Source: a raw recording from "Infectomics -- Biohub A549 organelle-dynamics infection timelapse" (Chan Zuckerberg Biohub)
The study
The archive films live human A549 lung adenocarcinoma cells carrying fluorescent organelle reporters, with and without Zika or Dengue virus, on a combined label-free and light-sheet microscope. With this marker there are 8 uninfected fields and 8 Zika fields.

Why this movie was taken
It is one field of the Zika set (MOI 5), part of a systematic collection and not chosen for any event. Top panel: fluorescence, green = G3BP1, a cytosolic protein that gathers in stress granules. A viral sensor (magenta) is listed, but this well shows only background there, so its cells appear to lack it; no channel reports which cells are infected. Bottom panel: label-free phase of the same field, one plane. 100 frames, 10 min apart, 15 to 31.5 h after infection (taking the archive's time as the first frame); virus was added before filming. 0.189 µm per pixel, field about 170 µm wide. Fluorescence is a projection that may miss part of the cell depth, shown with fixed contrast and gamma 0.7; the brightest parts can saturate. Bleaching, drift and focus are uncorrected. Other fields of this well may overlap.

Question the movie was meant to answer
In a Zika-exposed culture, does the distribution of G3BP1 or the shape and state of the cells change over these hours, and if so when and in which cells?

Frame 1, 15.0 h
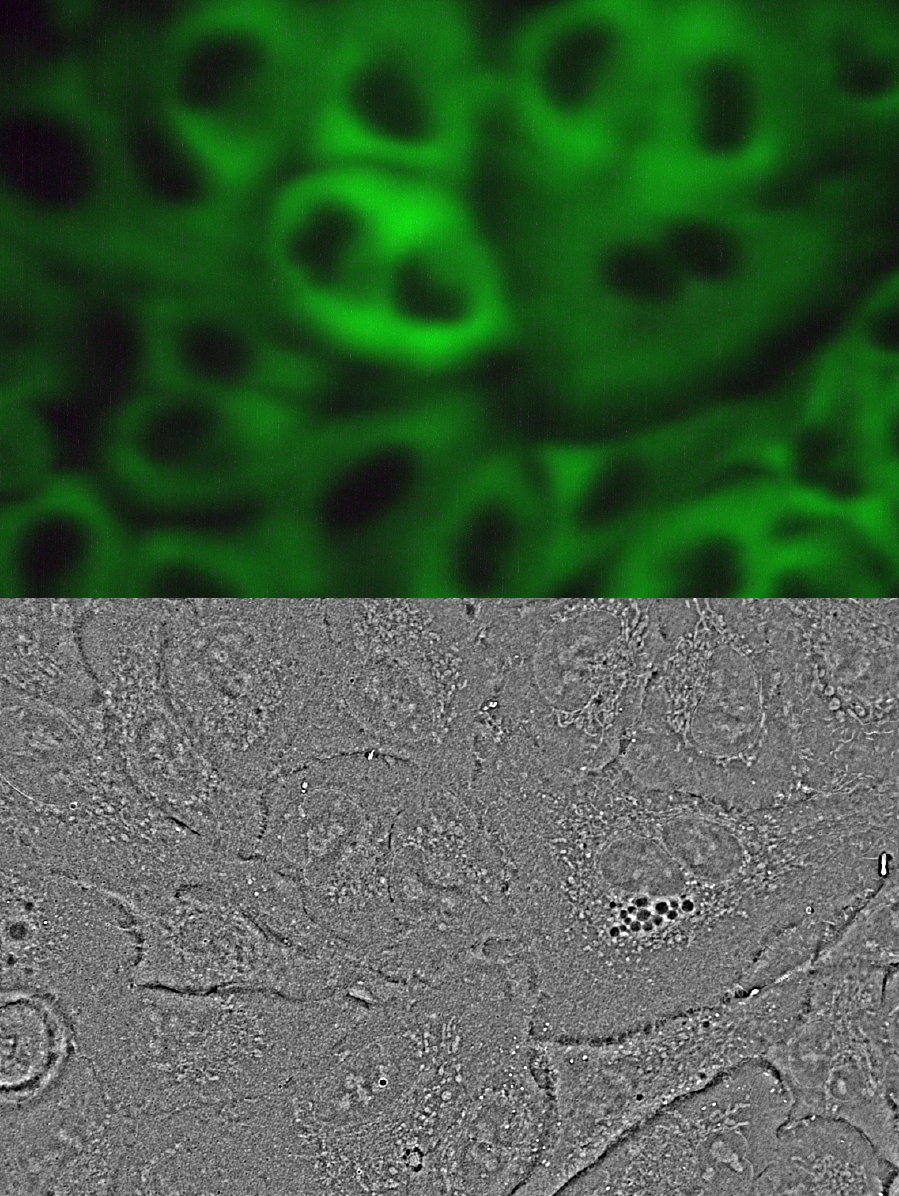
These A549 cells form a nearly confluent epithelial sheet whose G3BP1 lies in the cytoplasm. G3BP1 is an RNA-binding protein, normally dissolved in the cytosol. When stress kinases such as PKR phosphorylate eIF2α and translation stalls, released mRNA binds G3BP1, which condenses with it into stress granules. Zika replicates on remodelled ER membranes around the nucleus, and its double-stranded RNA could trigger this response. In other work, however, Zika often suppresses granule assembly and uses G3BP1 for its own replication [PMC6613768]. The movie therefore asks whether G3BP1 condenses, stays dispersed, or changes as cells sicken.

At 15 h, G3BP1 is excluded from the nuclei, but fluorescence is far out of focus, so this frame cannot tell whether any cell already holds granules. Its level differs between cells, probably through reporter expression and cell thickness. The brightest region surrounds two nuclei; phase hints at a border between them, so these may be two neighbouring cells, perhaps sisters. Beside them, a very large, spread cell has two touching nuclei and a juxtanuclear cluster of dense round bodies, probably lipid droplets or vacuoles. Neither feature identifies infection, since A549 cultures can contain binucleate cells. Most cells are flat with intact nuclei; one at the edge of the field is rounded.

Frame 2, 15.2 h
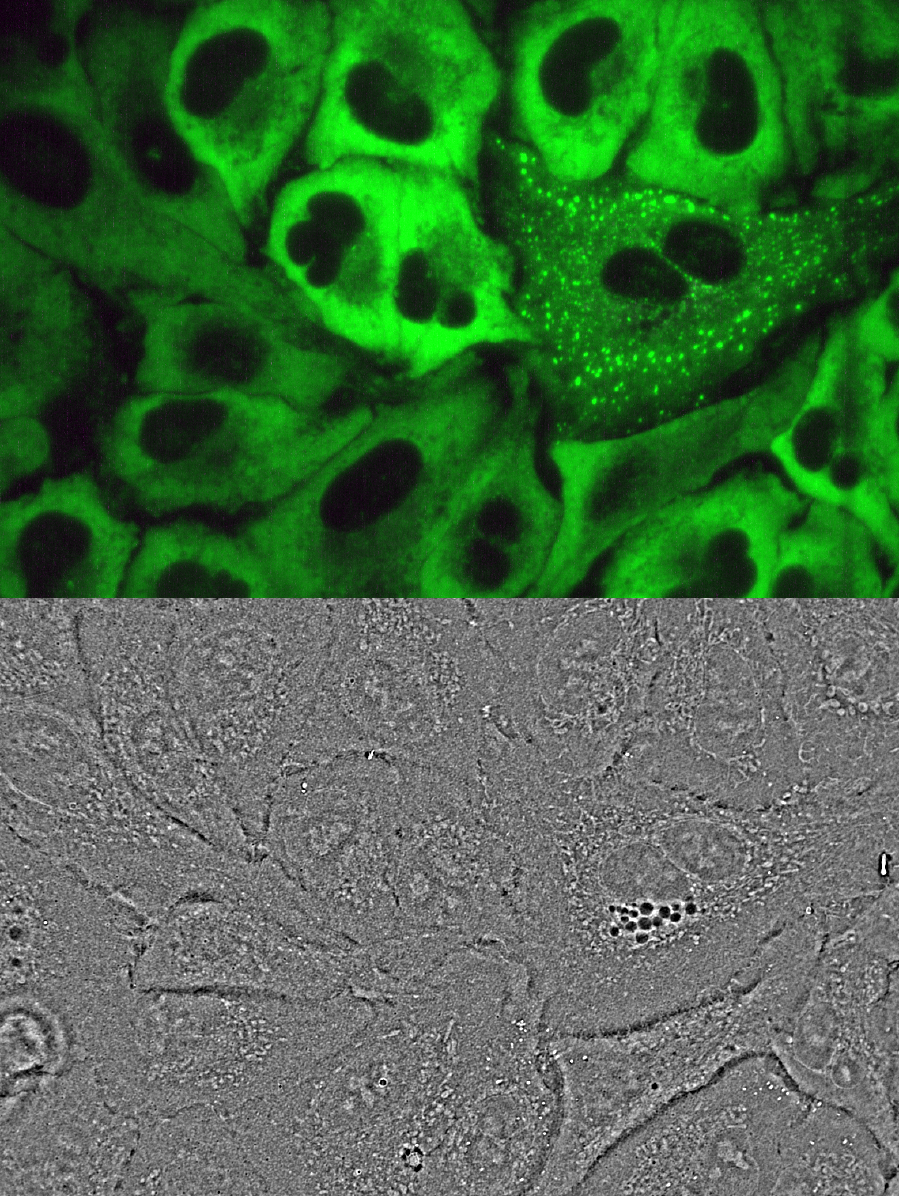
The large binucleate cell is in a stress-granule state: hundreds of G3BP1 condensates, up to about 1-2 µm, fill its cytoplasm, larger toward the periphery, with less G3BP1 dispersed between them. Its translation has probably stalled, releasing mRNA that binds G3BP1, perhaps through PKR sensing viral RNA, though binucleate stress unrelated to infection is possible. Fluorescence focus sharpened sharply here, so these granules may already have existed at 15.0 h, and the onset is unknown.

Its neighbours keep G3BP1 dispersed, so the response is cell-specific. The bright region is two cells with a visible border, each with a lobed or divided nucleus. Several others have kidney-shaped nuclei with a G3BP1-poor zone in the hollow. Zika's juxtanuclear ER factories could indent nuclei this way, but indented and lobed nuclei with the same pale hollow are also common in uninfected fields of this set, so nuclear shape says little about infection here. The granule-bearing cell's nuclei remain smooth ovals, and phase shows it still flat and intact.

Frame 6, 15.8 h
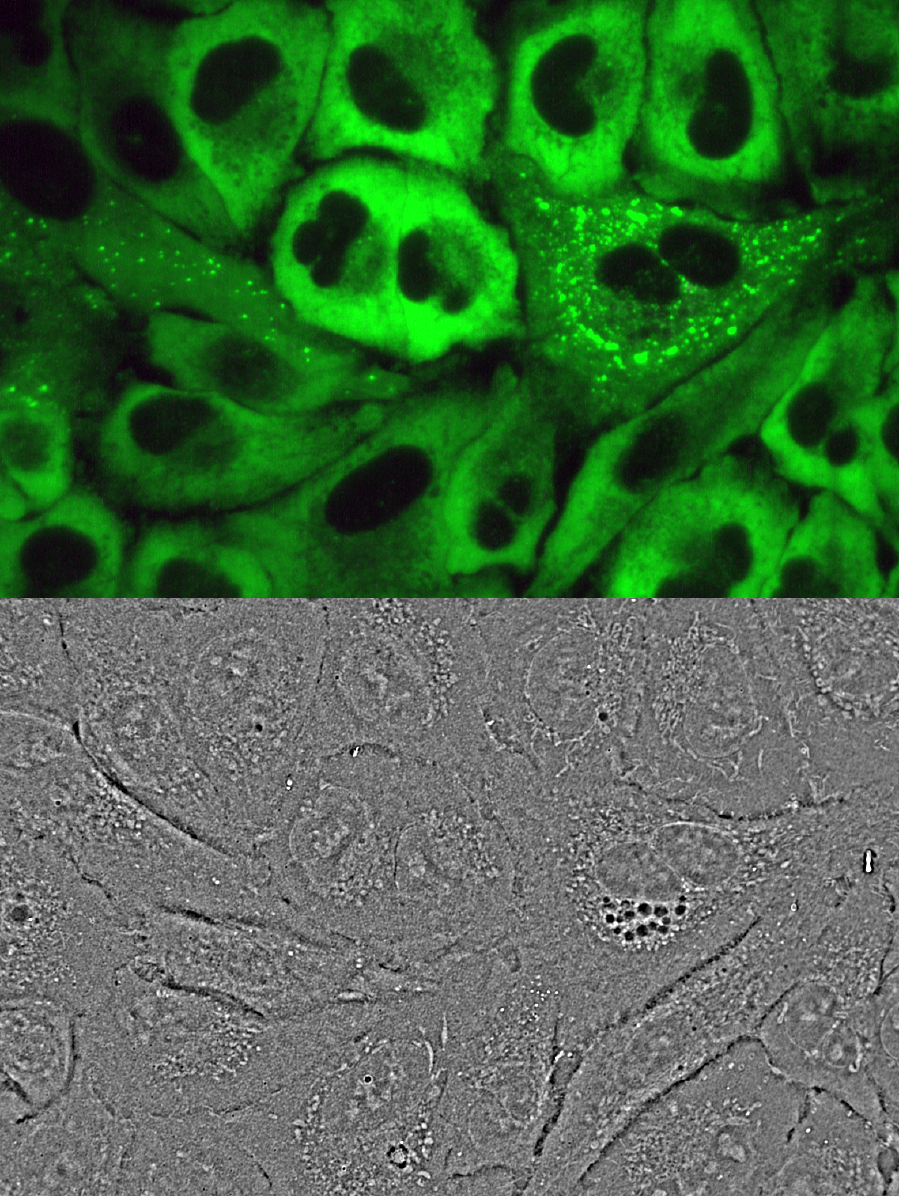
A second cell has entered the stress-granule state abruptly. The large, dim cell beside the bright pair had smooth G3BP1 in sharp focus at 15.2 h and carries dozens of small granules ten minutes later; by 15.8 h they are larger and distinct. Its neighbours stay smooth in equally good focus, so this onset is real and again cell-autonomous. The field-edge cell below it, separated by a clear border and smooth until about 15.5 h, now gains coarse granules of its own, a third responder.

In the binucleate cell, the granules are coarsening: fine puncta give way to larger, irregular clumps, probably as liquid-like condensates collide and fuse. They also gather around the nuclei, leaving a dim rim. Dynein-driven transport could do this, as could retraction or thinning of the cell edge, while the elongated neighbour moves closer.

The rounded cell at the edge has flattened and respread against a second small cell across a new border. It showed no nucleus while round, so it had probably just divided; neither daughter shows granules. The kidney-nucleus cells remain granule-free, and infection status stays unknown.

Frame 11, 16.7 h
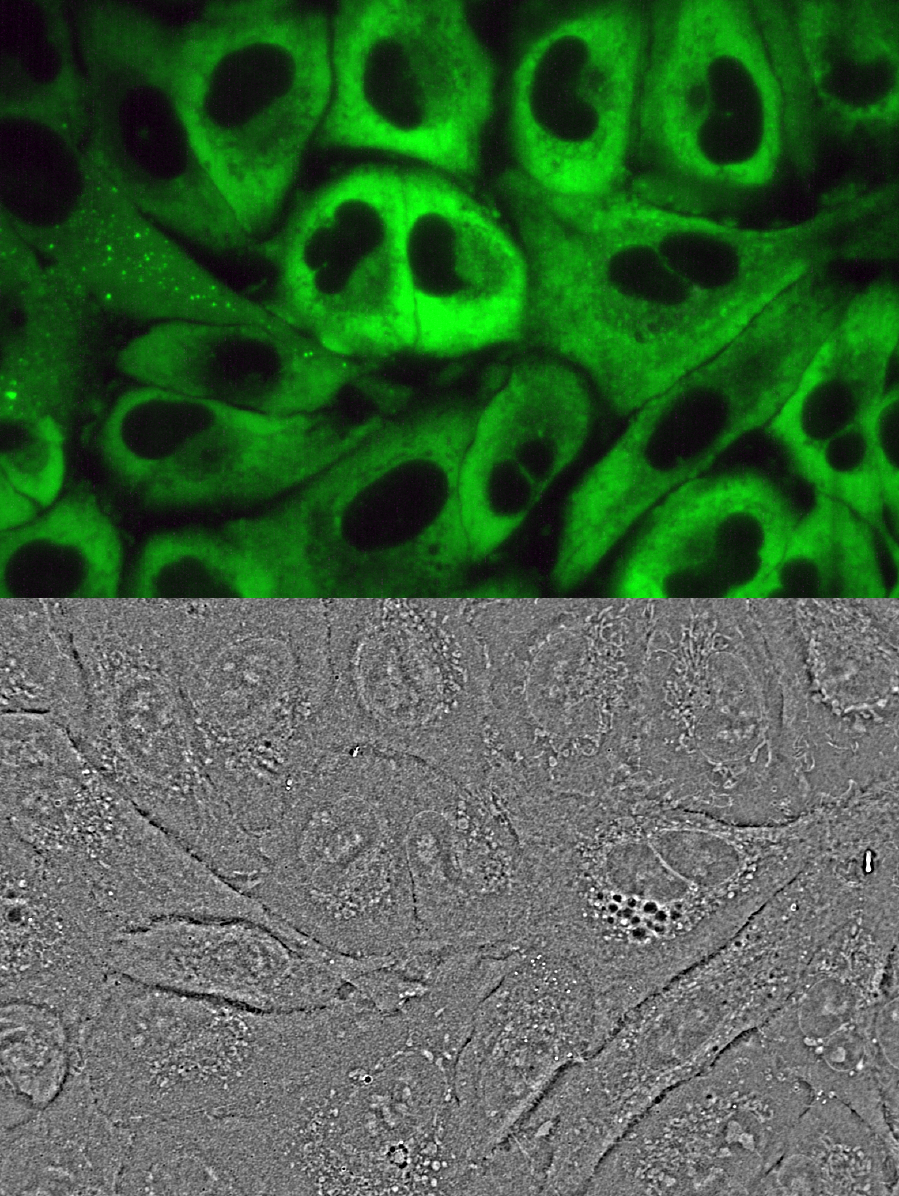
The binucleate cell has left the stress-granule state. Its condensates were still abundant at 16.2 h, then shrank and dimmed through 16.3 and 16.5 h, and by 16.7 h only faint specks remain. Dispersed G3BP1 rises across the cytoplasm as they fade, so the protein is probably returning to the cytosol rather than being degraded. Focus cannot explain this, because the second cell keeps its granules.

Disassembly within about half an hour suggests that translation has restarted: GADD34-PP1 dephosphorylates eIF2α, mRNA re-enters polysomes, and G3BP1 loses its RNA scaffold. In other work, hepatitis C-infected cells cycle granules on and off through PKR and GADD34. Viral suppression, or recovery from a non-viral stress, would look the same here.

The cell stays flat with intact nuclei and its cluster of round bodies. G3BP1 now refills its formerly dim rim, weakening my idea of edge retraction. The second cell and the field-edge cluster remain granular, so each cell keeps its own timing.

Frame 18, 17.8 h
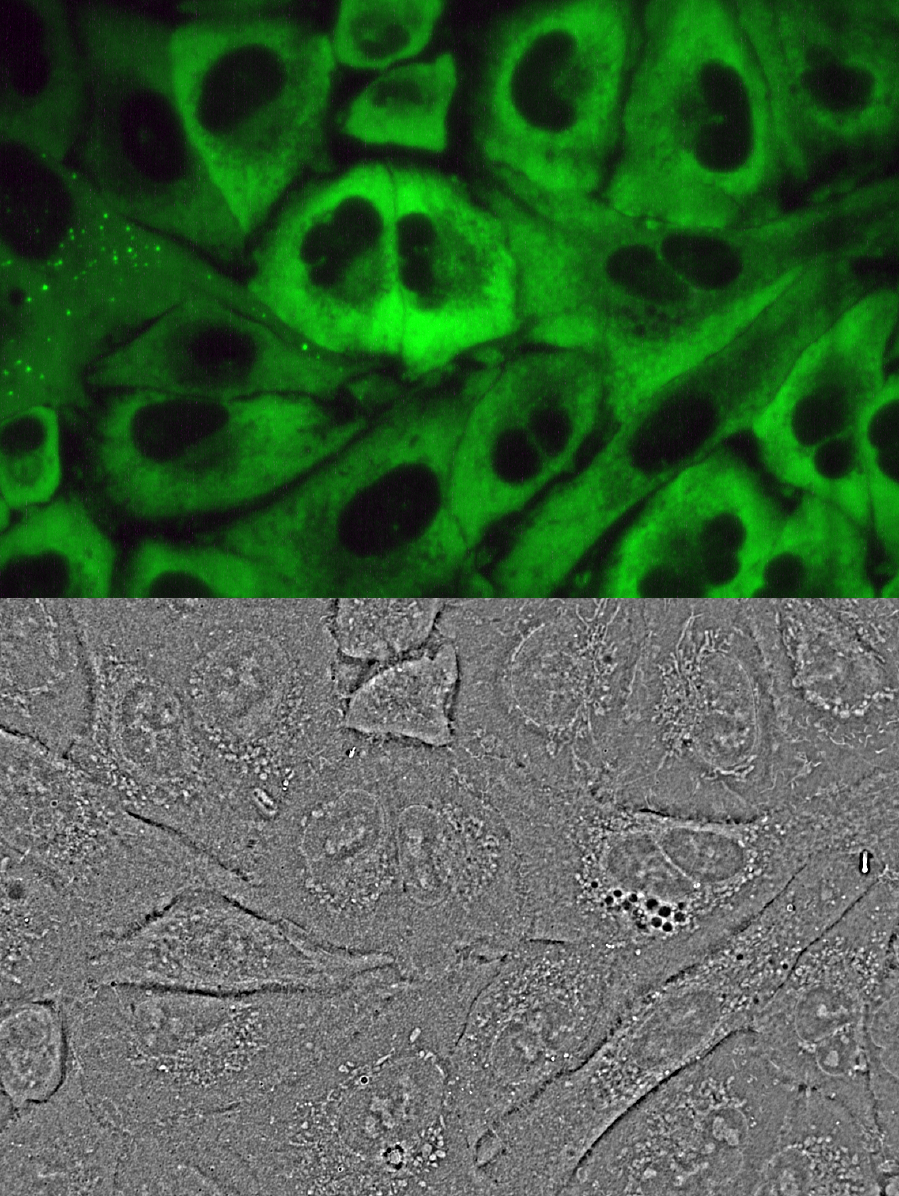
The cell just above the bright pair completes mitosis, showing that division continues in this exposed culture. Flat with an intact nucleus at 17.0 h, it has contracted and lost its G3BP1-free nucleus by 17.3 h, as expected when the nuclear envelope breaks down. It rounds by 17.5 h, cleaves by 17.7 h, and by 17.8 h its two daughters are spreading and excluding G3BP1 from re-forming nuclei. No obvious granules appear, although translation usually falls in mitosis, so whatever lowers synthesis here does not visibly condense G3BP1. Division reveals nothing certain about infection.

The binucleate cell loses its last specks by about 17.0 h and keeps G3BP1 dispersed, with no second granule cycle yet. Its round bodies exclude G3BP1.

The large dim cell remains granular two hours after onset. Its granules now look fewer and lie nearer its nucleus, consistent with fusion and inward transport. The field-edge cell also stays granular; the border between the two is no longer resolved, probably because their thin margins overlap.

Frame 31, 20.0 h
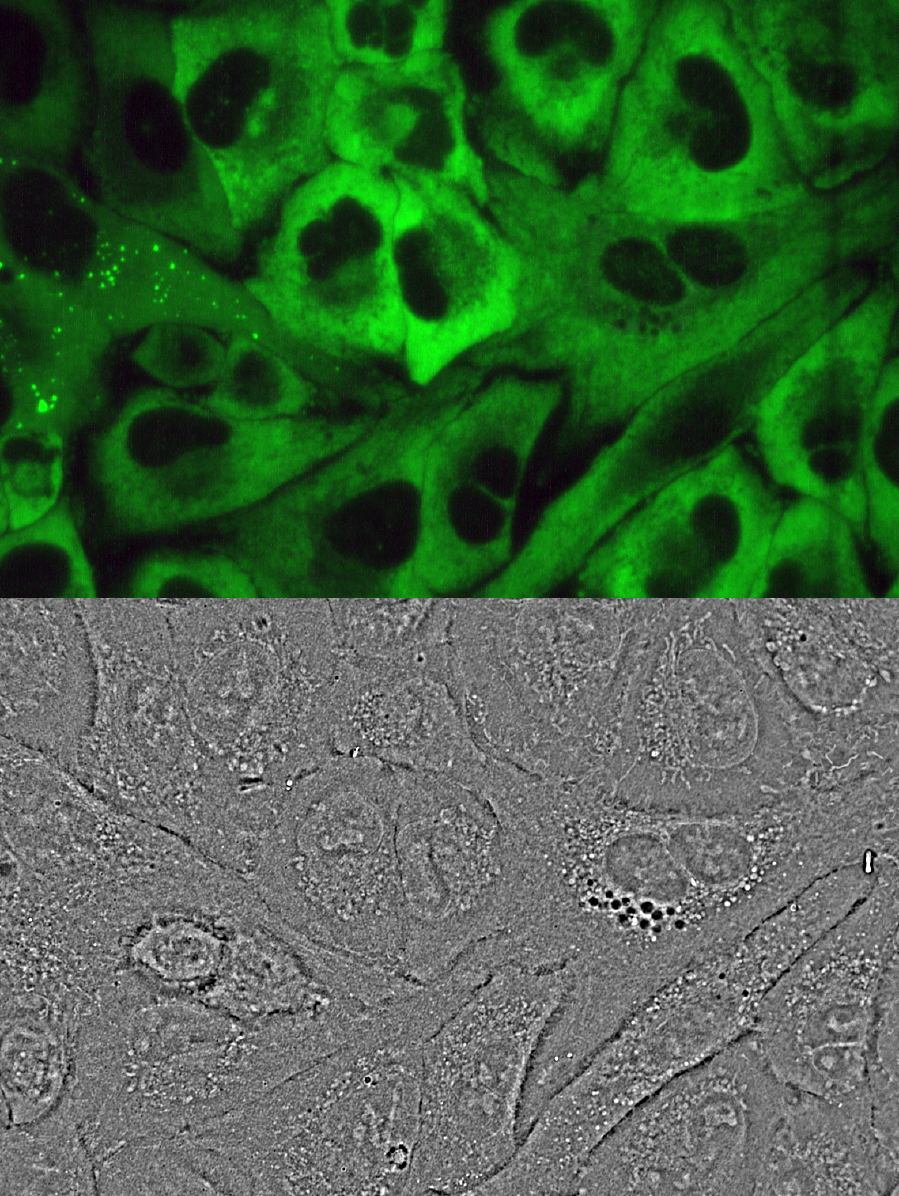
A second neighbour, the spindle-shaped cell beside the granular one, divides without forming visible granules. Its nuclear exclusion of G3BP1 fades by 18.5 h, it is round by about 18.7 h and cleaving by 19.2 h, and by 20.0 h both daughters exclude G3BP1 from re-formed nuclei. Cell-cycle progression therefore continues right beside a stress response.

The large dim cell stays granular more than four hours after onset, unlike the binucleate cell; its eIF2α block may persist where the other cell's lifted. In the field-edge cell, bright clumps larger than its other granules grow beside a small cell from about 19.0 h, probably by fusion. The binucleate cell remains dispersed: its faint 19.3 h specks also lie over several cells' nuclei and vanish, suggesting a focal-plane effect, not a second cycle.

The earlier daughters have spread, with indented or lobed nuclei. In the lower one from about 18.8 h, newly in a cell to its left, and in the small edge cell, G3BP1 is enriched beside the nucleus. This could reflect early condensation, viral ER remodelling or simply thicker cytoplasm.

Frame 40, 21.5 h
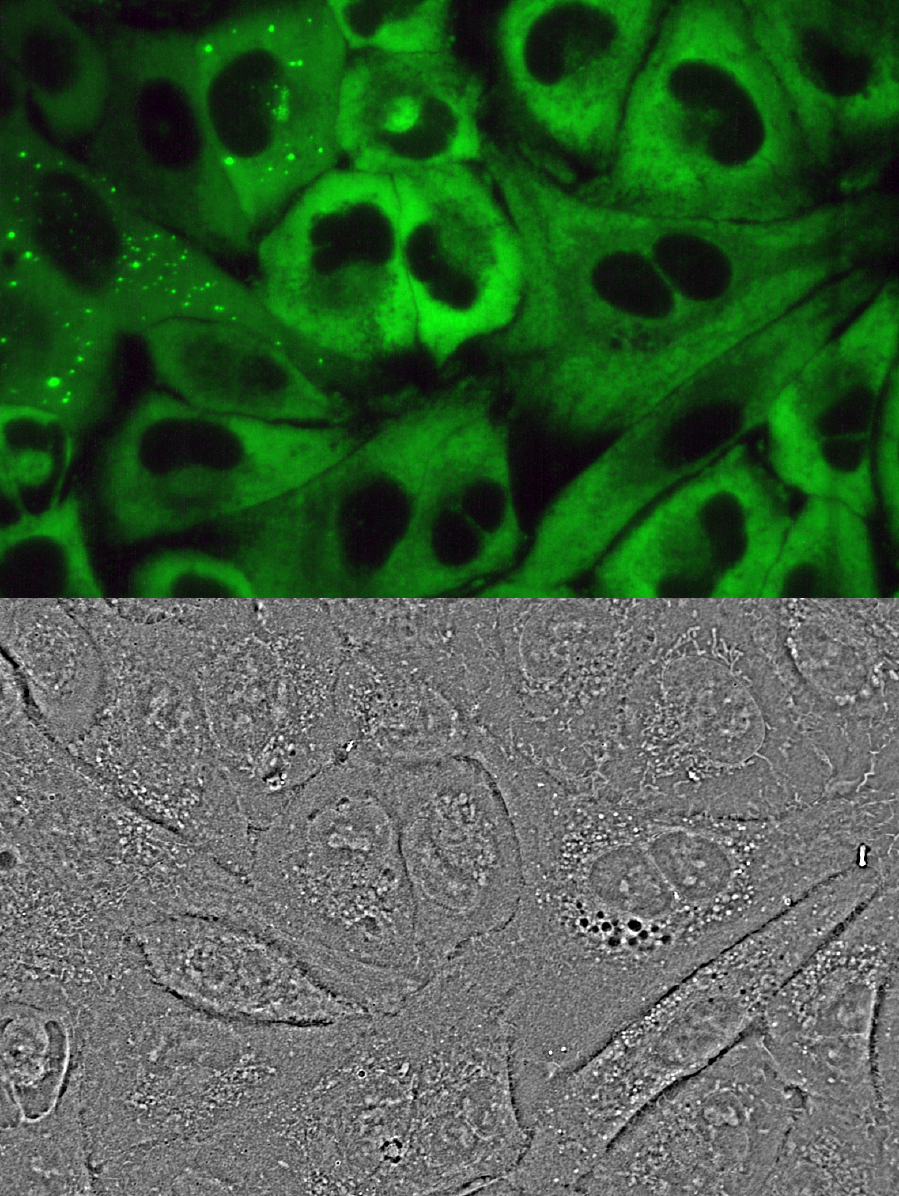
Another cell enters the stress-granule state: the one left of the earlier daughters, in which I noted G3BP1 beside the nucleus; I will call it the third cell. That patch sharpens by about 20.5 h, granules appear across the cytoplasm by 20.8 h, and at 21.5 h some sit beside the nucleus while others reach the periphery. Its dispersed G3BP1 dims meanwhile, suggesting recruitment from the cytosol. The juxtanuclear patch was probably an early stage of condensation, weakening my thickness explanation. The lower daughter also concentrates G3BP1 into a compact mass in its nuclear hollow, but without scattered granules; it may follow or be a different structure.

The small edge cell begins to vacuolate: G3BP1-free, phase-smooth pockets open by about 20.8 h and by 21.5 h leave a thin rim of cytoplasm around its nucleus and juxtanuclear mass. The large dim and field-edge cells remain granular after nearly six hours, while the binucleate cell stays dispersed.

The spindle cell's division may have failed. The border between its daughters disappears after 20.5 h and one spindle outline remains. Furrow regression would leave a binucleate cell, although overlapping daughters remain possible.

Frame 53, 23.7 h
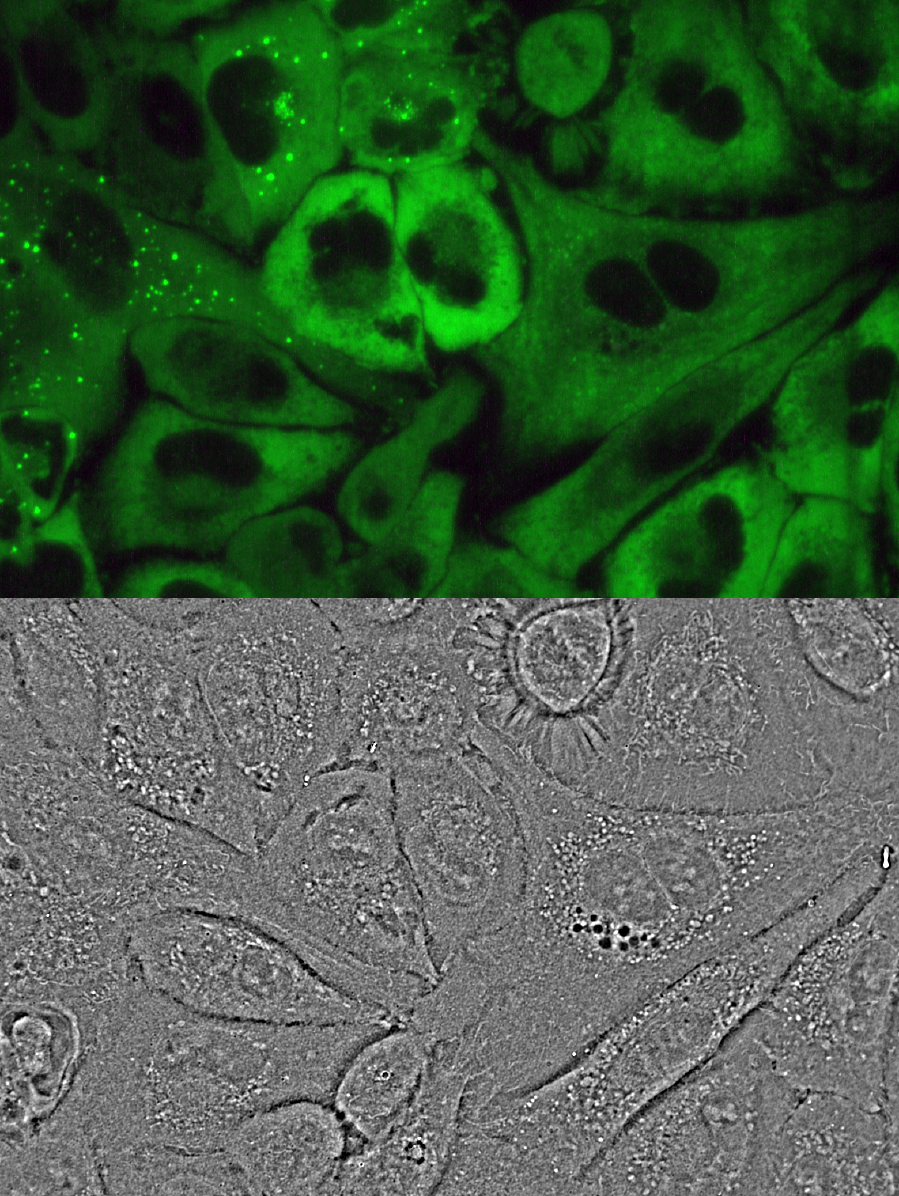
The earlier division's two daughters both enter the stress-granule state. In the lower one, the fourth cell, granules appear across the cytoplasm at 21.8 h while the compact G3BP1 mass in its nuclear hollow persists; by 22.2 h the mass has broken into smaller puncta and the dispersed pool has dimmed. The mass therefore looks like an early condensate. Its upper sister follows at about 23.3 h, without a juxtanuclear mass in view. Sisters responding 1.5 hours apart could reflect a shared history.

The small edge cell's juxtanuclear mass also breaks into puncta by 22.7 h, and others dot the thin rim around its enlarging vacuoles, so one cell can hold both vacuoles and granules. The third, large dim and field-edge cells stay granular; the binucleate cell shows no clear second cycle.

Division continues without visible granules. A cell below the bright pair loses nuclear exclusion by 22.7 h, rounds, and by 23.7 h appears as two respreading daughters. By then another cell has rounded on retraction fibres, its nuclear exclusion lost, probably entering mitosis. The left cell of the bright pair develops G3BP1-free spaces from about 22 h, perhaps vacuoles or local thinning.

